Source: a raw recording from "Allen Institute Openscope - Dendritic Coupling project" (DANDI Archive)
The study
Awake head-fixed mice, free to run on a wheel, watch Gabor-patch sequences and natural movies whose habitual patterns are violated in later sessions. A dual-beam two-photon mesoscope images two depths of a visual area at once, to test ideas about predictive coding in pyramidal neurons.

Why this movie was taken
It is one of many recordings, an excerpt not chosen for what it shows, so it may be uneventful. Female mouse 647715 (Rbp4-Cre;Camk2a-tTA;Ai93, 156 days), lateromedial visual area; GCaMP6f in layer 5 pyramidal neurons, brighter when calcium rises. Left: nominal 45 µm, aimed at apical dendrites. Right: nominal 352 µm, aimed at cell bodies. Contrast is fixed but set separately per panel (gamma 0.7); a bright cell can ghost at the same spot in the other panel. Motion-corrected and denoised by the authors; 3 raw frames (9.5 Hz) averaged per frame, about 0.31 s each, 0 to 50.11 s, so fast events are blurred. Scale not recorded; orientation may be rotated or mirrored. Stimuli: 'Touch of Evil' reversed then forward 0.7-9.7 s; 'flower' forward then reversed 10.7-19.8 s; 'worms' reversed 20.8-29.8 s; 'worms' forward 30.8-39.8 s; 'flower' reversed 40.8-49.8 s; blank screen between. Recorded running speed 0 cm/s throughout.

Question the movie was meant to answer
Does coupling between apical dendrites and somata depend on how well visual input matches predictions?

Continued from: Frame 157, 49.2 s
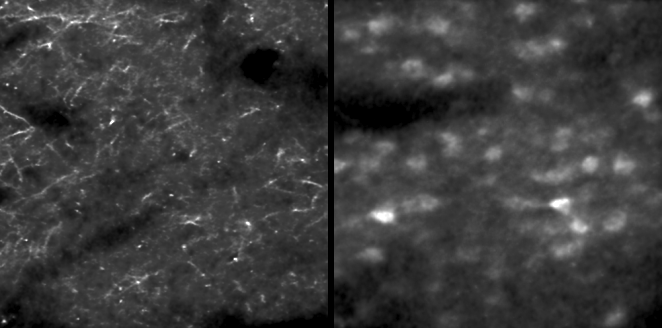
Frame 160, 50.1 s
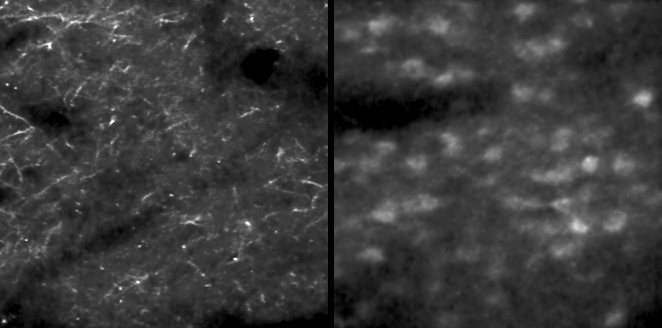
Layer 5 output dies down as reversed 'flower' ends. The lower-left soma, still rising at 49.2 s, loses most of its excess signal by 49.5 s and is close to the elongated patch beside it by 49.8 s. It therefore stopped spiking abruptly, and its calcium cleared within about half a second. The triangular soma dims over the same interval, but a little more gradually. Its leftward process stays visible as the cell body fades, so that process is seen partly by resting indicator fluorescence. One compact soma in the right-hand group brightens slightly, too little to call a burst.

The tuft shows no large event. Both bursts decline before the clip ends at 49.8 s, so its offset did not stop them, and the last frame shows no immediate offset response; a later one cannot be excluded.

Across the excerpt, many somatic bursts lacked a visible tuft event and some tuft events lacked a visible somatic burst. The clearest repeated match is the lower-left tuft segment with the right-edge soma, once in each direction of 'flower'. With one event per direction and no traced dendrite, this cannot show whether expectation changes their coupling.

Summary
Layer 5 pyramidal neurons combine tuft, basal and perisomatic input and send out spikes; GCaMP6f reports the calcium that follows. In this stationary mouse, output stayed sparse, passing between single somata and small groups (6.9-7.2, 12.3-12.9, 15.4, 36.9 and 47.9-48.8 s). Most bursts rose within 0.3-0.6 s and faded within about a second. No clip onset evoked an immediate population response, and a few cells were active with the screen blank. Two somata, near the right edge and near the top, fired at 12.3-12.6 s in forward 'flower' and again at 47.9-48.5 s in the reversed clip, when nearly the same images were on screen; a third, triangular soma fired before them in one direction and after them in the other.

Tuft activity ranged from confined segments (42.2-42.5 s) to large events: separated segments at 3.2 s, the bent branch at 12.9-13.6 s, upper-left branches at 27.1 and 35.9 s, two separate sets at 31.8 and 33.4-33.7 s, and the densest spell at 36.9-38.4 s, when a lower-half fork, upper segments and a left-edge fork fired in turn. Such extended events probably reflect dendritic spikes or strong back-propagation. By 50.1 s activity had died down.

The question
The movie gives a hint but not an answer. Reversed playback is the pattern violation. One short lower-left tuft segment brightened with the right-edge soma in forward (12.3 s) and reversed (47.9 s) 'flower', with similar dendritic signals, so coupling in this pair, if it is one, looked alike in both orders. In another recording of the same field three days later, the segment's only event again came with that soma, during a different clip. Elsewhere soma and tuft dissociated: at 15.4-15.8 s an upper-left soma fired without the bent branch, and at 27.1 s a branch flared without a clear somatic burst. In primary visual cortex about 40% of layer 5 somatic events fail to appear in the tuft, whereas tuft events nearly always appear in the soma [PMC6974354], so unmatched tuft events here probably belong to cells outside the field. No branch is traced to a soma, and one event per order cannot measure an effect of expectation.

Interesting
1. The top soma fired about 1.6-1.9 s into forward 'flower' and at nearly the mirrored time in the reversed clip, and did so again in the later recording. It probably follows an image rather than its predictability. Confidence is moderate to high for this cell, low for the ensemble. Many repeats of both orders would test it.

2. Two sets of tuft branches fired together at 3.2 s but separately at 31.8 and 33.4-33.7 s, and the second set again fired as a unit in the later recording. They probably belong to two neurons that were only once co-active. I am fairly confident of the grouping. Sparse labelling with traced reconstruction would confirm it.

3. A thick left-edge segment brightened alone at 42.2-42.5 s and was dim by 43.2 s. It could be local input or a branch spike, though branch-specific events are rare in other work [PMC6974354]; confidence is low to moderate. Faster imaging with glutamate and calcium indicators, plus local NMDA-receptor block, would discriminate.

